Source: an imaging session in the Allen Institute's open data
# Most inhibitory neurons in a running mouse's upper visual cortex prefer faint patterns

Inhibition is often pictured as a brake that presses harder as sensory input grows. In this patch of primary visual cortex, most inhibitory neurons did the opposite. Of 478 cells, 72% responded less as the contrast of a moving pattern increased. As a group they were excited by a barely visible pattern and suppressed by a bold one. Only 17% responded more as contrast rose.

Then, 43 minutes into the recording, the majority reversed its preference within about a minute. The bold pattern that had suppressed these cells now excited them, as a faint one had before. The cause is unknown, but the cortex behaved as if its visual input had weakened.

## The circuit and the experiment

Cortical inhibitory neurons come in a few families. Parvalbumin (PV) cells inhibit the cell bodies of excitatory neurons, and somatostatin (SST) cells inhibit their dendrites. VIP cells mainly inhibit SST cells, which inhibit them in return. Neurogliaform cells, common near the surface, spread a slow, diffuse inhibition.

Other work has shown that SST cells prefer high contrast and VIP cells low contrast (Millman et al., 2020, eLife). Neurogliaform cells in layer 1 also prefer low contrast, whereas those in layer 2/3 prefer high contrast during running (Huang et al., 2024, Research Square preprint). Recording the families together shows how the whole inhibitory population divides its activity, although no cell's family is known here.

The mouse was a female of five and a half months, from the Allen Institute's Learning mFISH project. Her inhibitory neurons carried the calcium indicator jGCaMP8s. Eight planes, each 400 µm wide, were imaged about 9.5 times a second for 63 minutes. They lay 38 to 304 µm deep, roughly from layer 1 to the border of layer 4.

She had no task. She watched drifting stripes, called gratings, that moved in one of eight directions for two seconds, with one second of grey between them. One kind of block varied contrast from 5% to 80% at a drift rate of 1 Hz. The other varied drift rate from 1 to 15 Hz at 80% contrast. Each block ran twice, with six minutes of grey screen at the midpoint. She ran for 94% of the session, typically at about 9 cm/s, so this is a portrait of an active cortex.

Activity is given as percentage change in fluorescence (ΔF/F). A response is activity in the last second of a grating minus activity just before it. Grating times were corrected for a 20-second logging offset, and the grating identities were reconstructed from the protocol and the responses. Numbers come from the first 43 minutes, which include only one drift-rate block, unless stated otherwise.

## 1. Contrast turns most inhibitory cells down

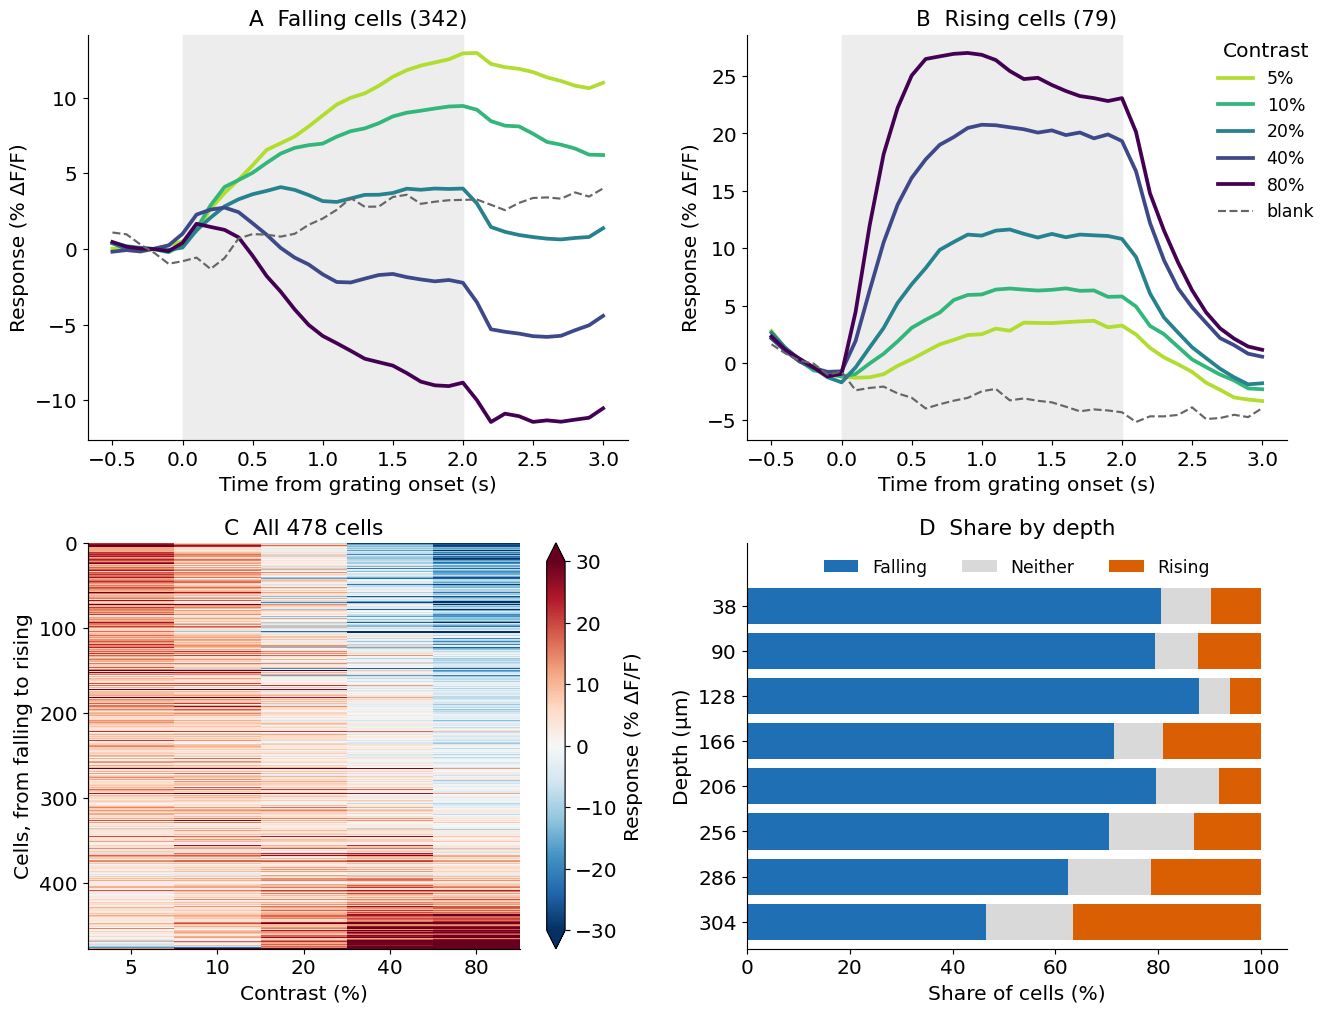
Responses declined significantly with contrast in 342 cells, here called falling cells, and grew in 79, called rising cells. These names describe the two sides of a continuum (panel C). They are not molecular types. About half of all cells responded best at 5% contrast, and another fifth at 10%.

Falling cells responded with +11.1% ΔF/F at 5% contrast, +3.7% at 20% contrast and −7.7% at 80% contrast (panel A). The 11 blank trials gave +3.0%, so faint gratings truly excited them and bold ones truly suppressed them. In 199 cells, 42% of the population, both the rise at the lowest contrast and the drop at the highest were individually significant. Rising cells climbed from +3.3% to +24.4% over the same range (panel B). They were too few to offset the majority: the average inhibitory cell went from +9.1% at the lowest contrast to −1.0% at the highest.

The preference was stable. Over 90% of cells classified in the first contrast block kept their sign in the second. It did not come from the glow of surrounding fibres, since 341 falling cells remained significant with no background subtracted and 312 with all of it subtracted. Bold gratings briefly sped the mouse up by about 3 cm/s, but all 342 remained significant when running speed was taken into account.

The balance shifted with depth (panel D). Falling cells made up 82% of cells at 38–128 µm and 46% at 304 µm. Rising cells made up 12% down to 256 µm, 21% at 286 µm and 37% at 304 µm.

Rising cells resemble published SST cells, though they could include layer 2/3 neurogliaform cells. The superficial falling cells resemble VIP and layer 1 neurogliaform cells. But falling cells are so numerous, even at depth, that they probably include PV cells too. A likely mechanism is that a large, bold grating recruits SST cells, which inhibit both the other interneurons and the excitatory cells that drive them. Mouse visual cortex is known to operate as an inhibition-stabilized network, in which inhibitory firing depends heavily on recurrent excitation (Sanzeni et al., 2020, eLife). In such a network, quieting the excitatory cells can take most inhibitory cells down with them.

## 2. Excitation comes first and suppression follows closely

The two groups' calcium signals registered contrast at different speeds. In rising cells, the difference between bold and faint gratings reached half its full size 0.2 seconds after onset. Falling cells needed 0.8 seconds.

Much of that lag probably belongs to the calcium signal, which falls more slowly than it rises. With its decay allowed for, falling cells reached the halfway point within about 0.2 to 0.4 seconds, depending on the decay assumed, and rising cells within about 0.1 seconds. In firing, the majority probably trails the minority by no more than a few tenths of a second.

The population's calcium response to a bold grating changed sign as the grating went on. In the first half second, 237 cells were significantly above their starting level and 41 below. In the last second, 124 were above and 221 below. The early rise in falling cells was small, about 1% ΔF/F. One second after the screen returned to grey, their gap between faint and bold trials was almost undiminished, partly because calcium lingers.

This order fits a circuit in which incoming excitation reaches many cells and recurrent suppression quickly overtakes it, although imaging at this rate cannot resolve synaptic delays.

Timing may also explain a disagreement with earlier work. Bugeon et al. (2022, Nature) found that most inhibitory families were predominantly excited by gratings. Their gratings were at most 60 degrees wide and lasted half a second, which is about when the average falling cell's calcium signal here first dropped below its starting level.

## 3. At minute 43 the contrast preference reversed, as if visual drive had collapsed

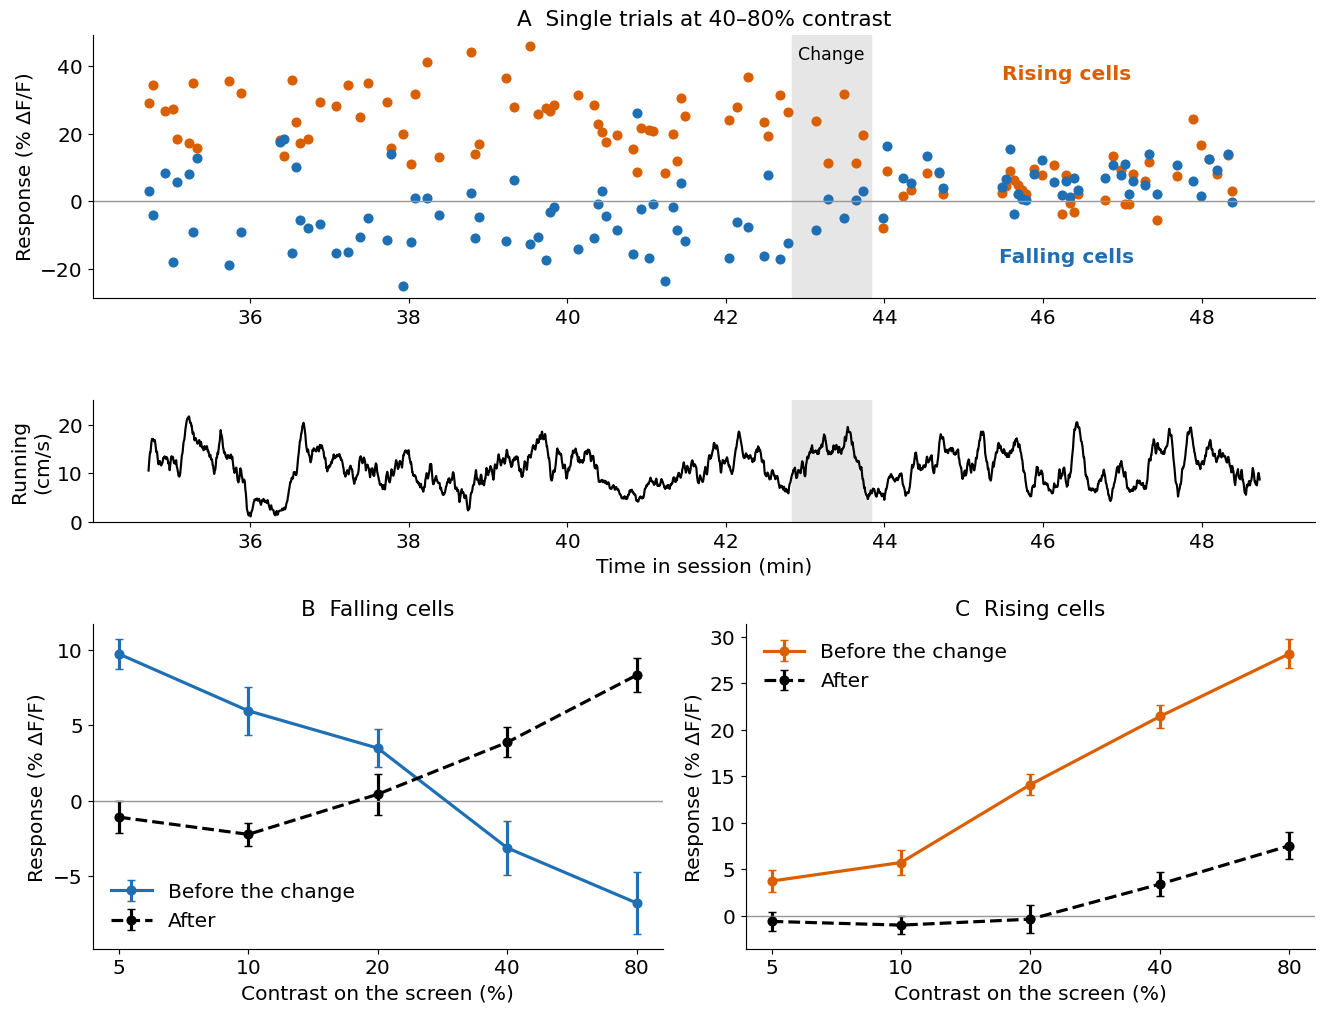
Between minutes 43 and 44, in the middle of a block, the response of rising cells to 80% contrast dropped from +28.2% to +7.5%. Falling cells did not simply fade along with them. Their response to the same gratings went from −6.8% to +8.3%, and they stopped responding to the faint gratings they had preferred (panels B and C; error bars are standard errors across trials).

For the remaining five minutes of the block, 84% of falling cells responded more as contrast increased, compared with 3% in the preceding eight minutes. The reversed preference was individually significant in 175 cells.

The population behaved as if the contrast had been turned down about sevenfold. Across all cells, the response to an 80% grating now best matched the earlier response to about 11% contrast (95% interval, 9–13%). It correlated at 0.68 with the earlier pattern for 10% contrast and at only 0.10 with the earlier pattern for 80%.

The mouse averaged 11.1 cm/s both before and after the change. The cells' mean brightness changed by about 1%, and the focal plane drifted smoothly, by about 7 µm over the whole session, with no jump. Losing focus would in any case shrink responses without reversing them.

My guess is that the image was degraded at the eye, by a partly closed lid or a film over the cornea. No recording of the eye or the screen was available, so a display fault or a change within the brain remains possible. If the guess is right, falling cells are tuned to weak input, whatever makes it weak.

The change was not a pure rescaling. In the final drift-rate block, rising cells recovered fully between minutes 54 and 59, then dropped again to about a fifth of their former response. During that recovery, when the mouse was running at about 19 cm/s, the suppression of falling cells by fast gratings, described next, did not return.

## 4. Fast motion suppresses the majority while barely driving the minority

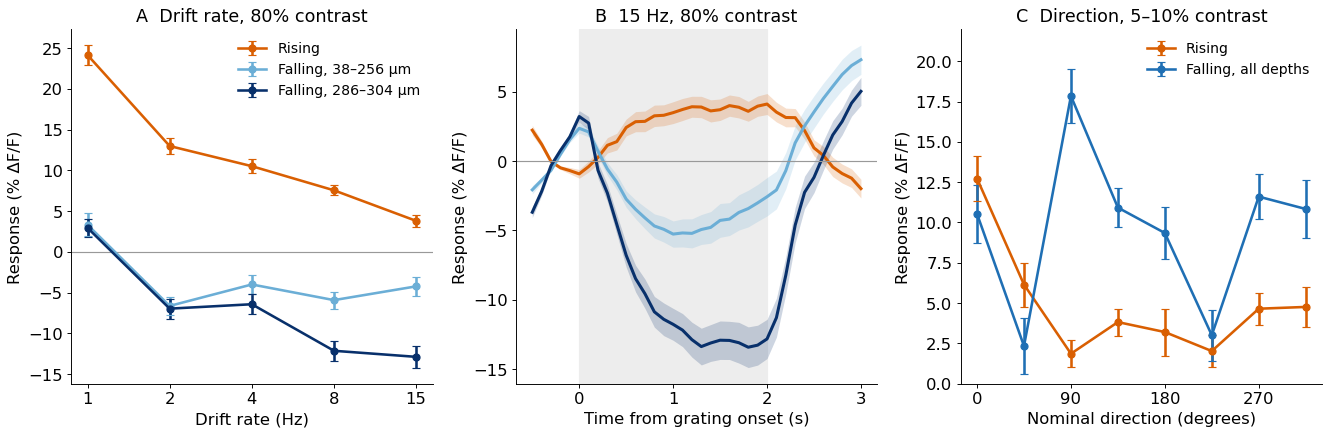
If rising cells alone cause the suppression, it should weaken whenever they respond less. Changing the drift rate contradicted this prediction.

Rising cells preferred slow motion, and 60 of the 79 responded best at 1 Hz. Their response shrank from +24.2% at 1 Hz to +3.8% at 15 Hz, about what a 5% contrast grating gave them. Yet falling cells as a group were suppressed at every rate from 2 to 15 Hz (panel A). The same small response in rising cells could thus accompany either excitation or suppression of the majority.

The deepest falling cells were the most sensitive to fast motion. At 15 Hz, the 68 falling cells at 286–304 µm dropped by 12.9%, against 4.2% for those above them. They rebounded to their starting level about half a second after the grating ended (panel B).

Recent history mattered as well. The 1 Hz, 80% grating appeared in both kinds of block, and rising cells answered it with about +24% in each. Falling cells gave −7.7% when it came among mostly fainter gratings and +3.3% when it came among equally bold, faster ones. About half of this gap was carry-over, since a cell already suppressed has less room to fall. Within the contrast blocks, the same grating gave −13% after a faint grating and −2% after a bold one. But falling cells also ended the grating at a higher level in the drift-rate block, 16% against 10%.

The average activity of rising cells therefore cannot be the whole cause of suppression. One candidate for a second source is a set of 34 cells, scattered through all depths, that preferred fast motion and responded with +22% at 15 Hz. More than half of them were themselves falling cells. Another is a withdrawal of excitatory input, which the strong effect near layer 4 would fit. Both are guesses, since excitatory cells were not recorded.

## 5. Faint gratings expose shared direction biases

At 80% contrast, rising cells as a group responded about equally to all eight directions, at +21% to +27%. At 5% contrast they responded mainly to one. That direction gave +11.2%, against +2.1% for the other seven, and 86% of rising cells shared the bias. It is nominally 0 degrees, which in Millman and colleagues' convention is front-to-back motion, the way the world flows past a running mouse.

Falling cells had a different bias (panel C above). At 5–10% contrast they responded most to the direction at right angles to this one, with +17.8%. They hardly responded to either direction along one diagonal, with +2.3% and +3.0%. These biases appeared in both contrast blocks, exceeded those of shuffled trials (p < 0.001) and were not explained by changes in running speed.

This is unexpected, because Millman and colleagues found the front-to-back bias in VIP cells, which prefer low contrast. Here it belonged to the cells that prefer high contrast. The absolute directions are inferred, so that comparison is tentative, but the difference between the two groups does not depend on the labels. Interneurons pool input from many neighbours. A plausible mechanism is that only the most sensitive input channels are active near threshold, so their biases show through until higher contrast recruits the rest.

## 6. On a grey screen the majority is active, and the two groups move together

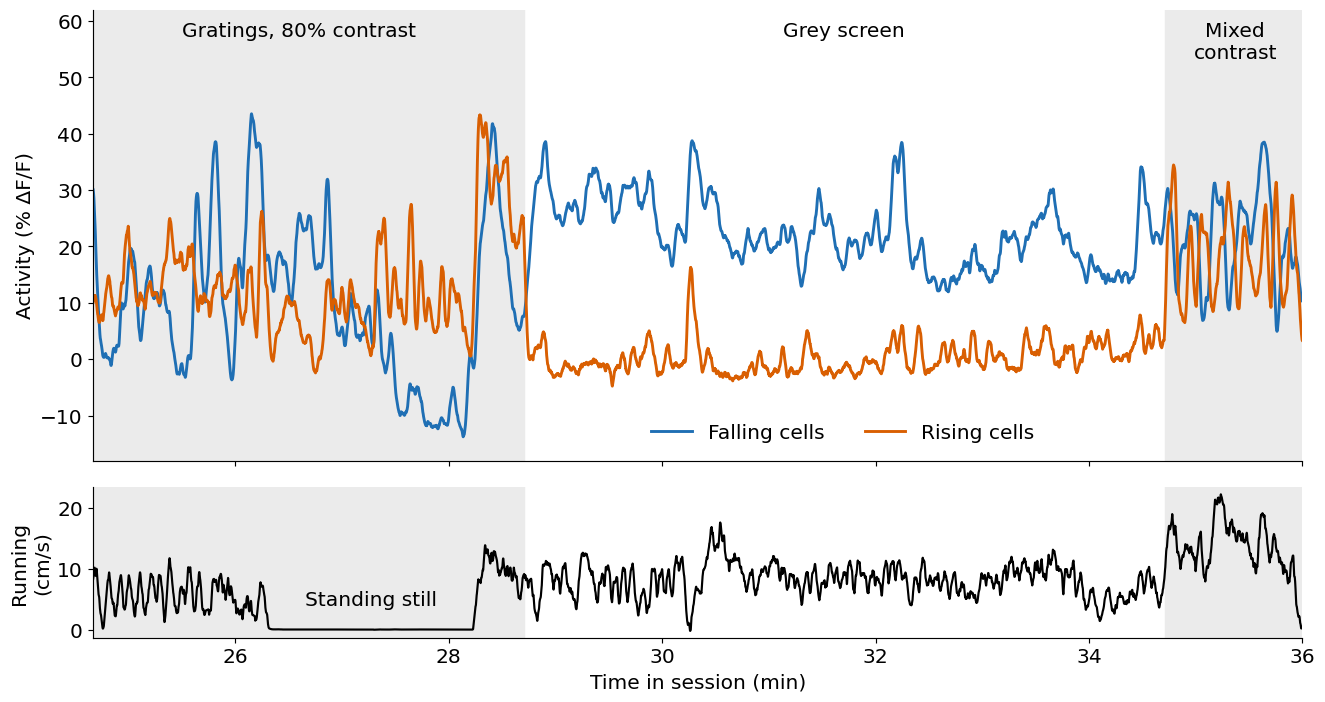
When the gratings stopped, the groups traded places. Over six minutes of grey, falling cells averaged 22.6% ΔF/F above their slow baseline, while rising cells averaged 0.3%. For comparison, falling cells reached 26.4% during the faintest gratings and 10.0% during bold ones in the contrast blocks. Of the falling cells, 82% were more active on grey than during those bold gratings. This high resting activity is what gives them room to be suppressed.

The opposition between the groups depended on the stimulus. Across the 40 combinations of contrast and direction, their mean responses correlated at −0.81. On the grey screen, their fluctuations around a slow trend correlated at +0.51, or about +0.3 with all background glow subtracted. Across repeats of the same grating they were unrelated, at 0.02, so an unusually large response in rising cells did not bring extra suppression.

Apart from that trend, the largest shared fluctuation on grey carried 92% of cells in the same direction, accounted for about 15% of the variance and had a time scale of 4.5 seconds. Cells at 38–128 µm followed it more closely (correlations of 0.36–0.40) than the deepest cells did (0.25).

Some of the visual organization persisted without a stimulus. Pairs of cells with similar grating preferences fluctuated together more on grey. The two measures of similarity correlated at 0.30, against at most 0.08 with cell identities shuffled, counting only pairs in different planes. A reasonable reading is that a common modulatory input lifts most of the cells, while similarly tuned cells also share more specific inputs.

## 7. The majority quietens when the mouse rests, though not always at once

The mouse made only two long pauses. In the first, which she entered by slowing gradually, falling cells were low from the start. They averaged 5.0% ΔF/F, compared with 21.7% in the running that followed. Rising cells barely differed, at 11.8% and 13.2%.

The second pause lasted almost two minutes and appears in the figure above. This time falling cells did not switch off when the wheel stopped. They averaged 19.4% through the first 30 seconds of stillness and sank to −8.9% only in the last 40 seconds or so. When she ran again they rebounded within seconds, averaging 23.3%, and rising cells surged too.

While she ran, the link to speed was loose. Averaged over ten seconds, falling cells' activity correlated with speed at 0.2 to 0.5 in the grating blocks. During the grey period, when she hardly stopped, the main shared fluctuation was almost unrelated to speed (correlation 0.06).

Falling cells may follow a state that usually accompanies running but can outlast it. Arousal is the obvious candidate. Cholinergic and noradrenergic axons in cortex are known to track pupil size and movement (Collins et al., 2023, eLife). But the delay appeared only once, while gratings were driving rising cells to just half their usual level, so a spell of weak visual input could also explain it.

Running did not seem necessary for the contrast preference itself. In the 23 contrast trials during which she stood still, only four or five per contrast, falling cells gave about +4% at 5% contrast, +10.2% at 10% and −5.8% at 80%.

## What the circuit appears to do

In this one mouse, contrast changed which inhibitory cells were active. A large population, most dominant near the surface, was active on a blank screen and somewhat more active with faint patterns. Bold, slow patterns recruited a smaller population, commonest at depth, within a fifth of a second, and the majority subsided soon after. Fast patterns suppressed the majority by what seems to be a partly separate route.

Fewer active interneurons need not mean less inhibition of excitatory cells, because many interneurons inhibit each other and calcium is an uneven measure of firing. If the families are as guessed, the handover would keep the dendrites of excitatory cells receptive while visual evidence is weak and restrain them once it is strong. If the reversal at minute 43 did come from weakened input, the circuit makes this adjustment according to the signal that actually reaches it.

